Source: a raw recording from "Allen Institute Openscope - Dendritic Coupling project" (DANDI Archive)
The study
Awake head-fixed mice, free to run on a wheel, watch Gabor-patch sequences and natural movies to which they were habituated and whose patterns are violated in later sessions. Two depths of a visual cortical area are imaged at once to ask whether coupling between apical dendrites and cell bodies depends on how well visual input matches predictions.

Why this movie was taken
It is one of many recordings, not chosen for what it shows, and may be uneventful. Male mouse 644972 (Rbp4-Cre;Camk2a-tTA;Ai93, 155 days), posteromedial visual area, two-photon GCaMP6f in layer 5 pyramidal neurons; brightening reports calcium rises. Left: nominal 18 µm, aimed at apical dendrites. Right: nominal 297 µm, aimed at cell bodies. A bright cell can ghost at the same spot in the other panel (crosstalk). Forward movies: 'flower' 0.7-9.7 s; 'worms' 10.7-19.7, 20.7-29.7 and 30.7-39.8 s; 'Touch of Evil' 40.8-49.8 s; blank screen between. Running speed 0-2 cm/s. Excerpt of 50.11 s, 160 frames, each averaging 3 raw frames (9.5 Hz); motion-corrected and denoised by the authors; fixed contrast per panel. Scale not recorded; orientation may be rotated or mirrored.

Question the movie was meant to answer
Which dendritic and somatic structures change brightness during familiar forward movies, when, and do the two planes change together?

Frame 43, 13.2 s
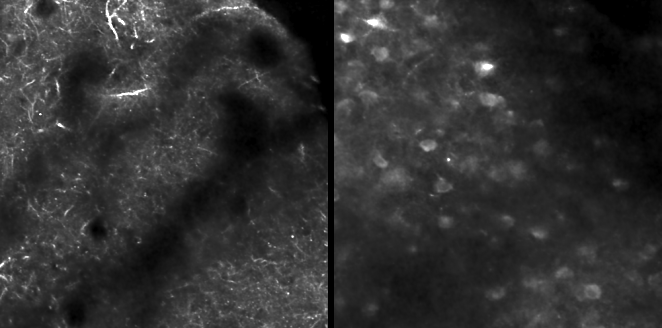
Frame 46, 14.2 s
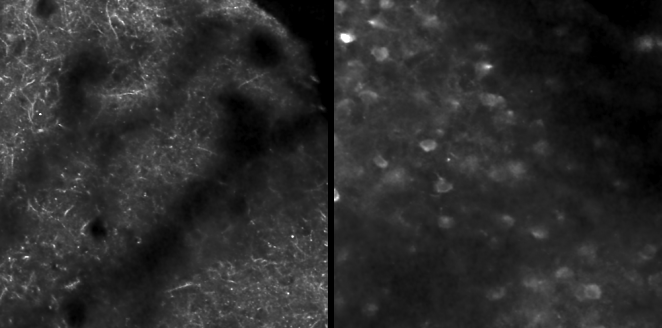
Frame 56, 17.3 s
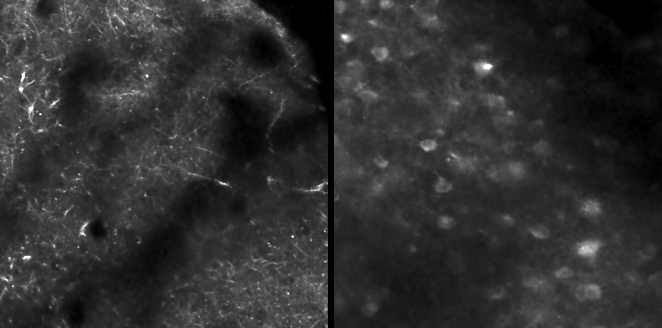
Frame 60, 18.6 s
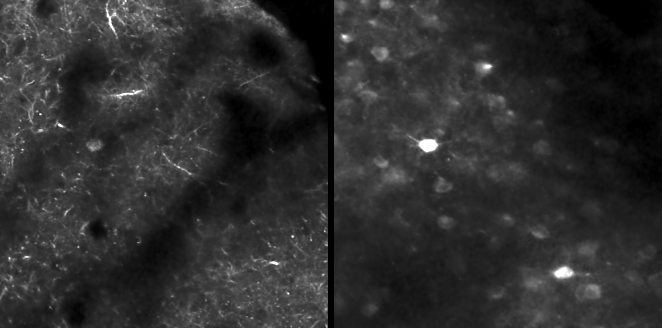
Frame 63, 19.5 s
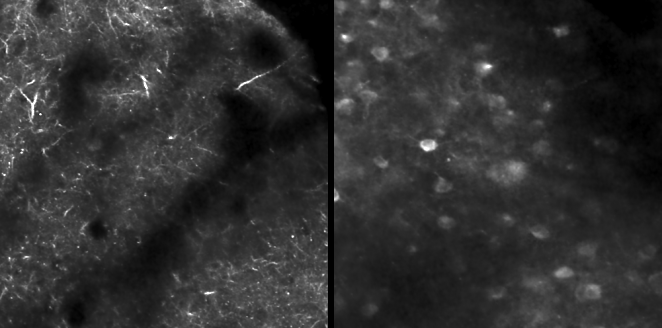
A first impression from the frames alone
Asymmetric coupling of the compact soma: one neuron with gated tuft invasion, or two overlapping structures?. The mid-top cluster lights strongly at 13.2, 27.7, 38.1 and 43.8 s, each time with this soma, but the soma also rises at 17.3, 25.2 and 30.9 s with the cluster silent or weak. That fits variable spike invasion of the tuft. In the close-ups, however, the object has two parts: a small, always bright spot on one side and a broader, dimmer body beside it, whose relative brightness seems to change between events (body large at 38.1 s, spot dominant at 43.8 s). Two overlapping cells, or a soma and a foreign process, could produce apparent uncoupling if only one owns the cluster. The body is also bright at 31.2 s with a weak cluster, so the simple two-cell version is not clearly supported.

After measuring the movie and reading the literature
One neuron whose far branches sometimes stay silent
A deep-layer visual neuron was matched by strong flashes of surface branches in four of its seven large activity bursts, by weak ones in two and by none in one, and its two-part look is not shown to be two cells.

What cannot be tested here comes first: without a z-stack, unclipped spot pixels or spike records, neither the number of cells nor the cause of the weak responses can be settled.

The asymmetry itself is seen. In seven large events of one deep-plane object, four superficial branch segments (pairwise r 0.84-0.95) respond strongly in four (13.2, 27.4, 38.1, 43.8 s), weakly in two (24.9, 30.6 s) and not at all in one (17.3 s). Templates from one hit at a time give 0.67-1.21 for other hits, 0.13-0.29 for the weak events and about zero for the failure. Of 62 deep maxima, this object follows the branches best. The long vertical branch at 13.2 s is foreign.

"Gated" is less secure. Hits are mostly the larger somatic events: unclipped flank size orders 11 of 12 hit/weak pairs, and the only inversion starts from raised calcium. The soma's crosstalk ghost, an unclipped but imperfect stand-in for its clipped core, orders 9 of 12, with the 43.8 s hit smallest. A size threshold may therefore explain most of it. The 17.3 s failure is prolonged, as spread-out firing would be; the 24.9 and 30.6 s events are not.

Is it two cells? The spot is clipped in all seven events, so changes judged by eye are unreliable. Unclipped flanks carry one component with 92.7% of variance, and the two events said to differ correlate at 0.95. Against this, the spot's edge follows the branches better than the body, and its ratio to the body is somewhat higher in hits. A linear mixture still mispredicts key events, and no second tuft recurs in the weak events.

A day earlier, the branch mask, placed by registration alone, follows the unclipped body at 0.84, above all 263 random placements (maximum 0.56). All six clear events there have branch responses, so the pairing repeats but the failures do not; 0 of 6 against 3 of 7 is compatible with chance. On day 162 the branches were not identifiable.

Data handling matters. The authors' denoising and three-frame averaging could shrink weak branch signals or blur event shape, and cannot be undone here; display clipping hides spot size and lowers hit gains; 50 s gives seven events. They could make an attenuated response look absent, but would hardly create selective branch flashes. Motion and focus are excluded as far as measured.

I favour one neuron (about 70%), with two structures the main rival (about 20%). Francioni and colleagues (PMC6974354) already report 39% of somatic transients undetected in the tuft of V1 layer 5 cells, mostly small but some large. What remains is one example in area PM.

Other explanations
1. Two overlapping structures, one owning the cluster (about 20%). For: visibly two parts whose relative brightness differs between sessions; tip follows cluster better than body (0.84 v 0.71) and tip/body ratio separates hits from weak events, narrowly. Against: near rank-one signal, spot/body r 0.95 on day 154, no second recurring tuft, and a tip+body+neuropil fit that over-predicts 17.3 s (0.29 v 0.10) and 30.6 s (0.55 v 0.26) and under-predicts 43.8 s (0.44 v 0.81). A second tuft could lie outside the field or differ between events.
2. Plain size threshold in one neuron; part of the best reading, not excluded. For: 11 of 12 flank pairs. Against: 9 of 12 by ghost, with 43.8 s smallest but a strong hit. The ghost is itself imperfect: r 0.67 with the core in unclipped frames, 0.90 with the body.
3. Cluster of another co-active cell (about 8%): disfavoured by uniqueness among 62 and recurrence on day 154.
4. Crosstalk, motion, focus (about 2%): the ghost sits elsewhere and rises in 7 of 7 events; sub-pixel drift.
5. Stimulus-locked gating: not supported. 17.3 s (6.6 s into 'worms') missed, 27.4 s (6.7 s into the next showing) hit; one pair.

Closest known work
PMC6974354 (Francioni 2019, opened) is nearest: V1 L5 neurons, GCaMP6, awake mice; 39% of somatic transients undetected in the tuft, almost all tuft events seen in the soma; small events fail most, some relatively large ones also fail; low-frequency backpropagation or inhibition proposed. Same: the asymmetry, its dependence on size, the overlap. Differs: area PM, simultaneous planes, familiar movies, one cell, GCaMP6f, ownership by correlation rather than tracing. Left as new: only one more example in another area. Beaulieu-Laroche 2019 (Neuron 103:235; not opened, known only through PMC6974354): high, more symmetric coupling with GCaMP6f. PMC10860604 (opened in passages): separate planes, cells not matched. PMC4358988 (abstract opening only): bursting as coincidence detection in V1 L5.

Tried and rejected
NMF on unclipped flanks: second component was neuropil and edge. Steepness as sole predictor: fails at 30.6 s. Linear tip+body regression: R2 0.77 but mispredicts key events. Alternative tuft shared by weak events: only the ghost. Soma-selected day-154 components: circular, replaced by registered mask and split halves. Template from pooled hits: replaced by single-hit templates. Day 162: poor local match (ncc 0.33), not counted. First drift script crashed, rerun in a check.

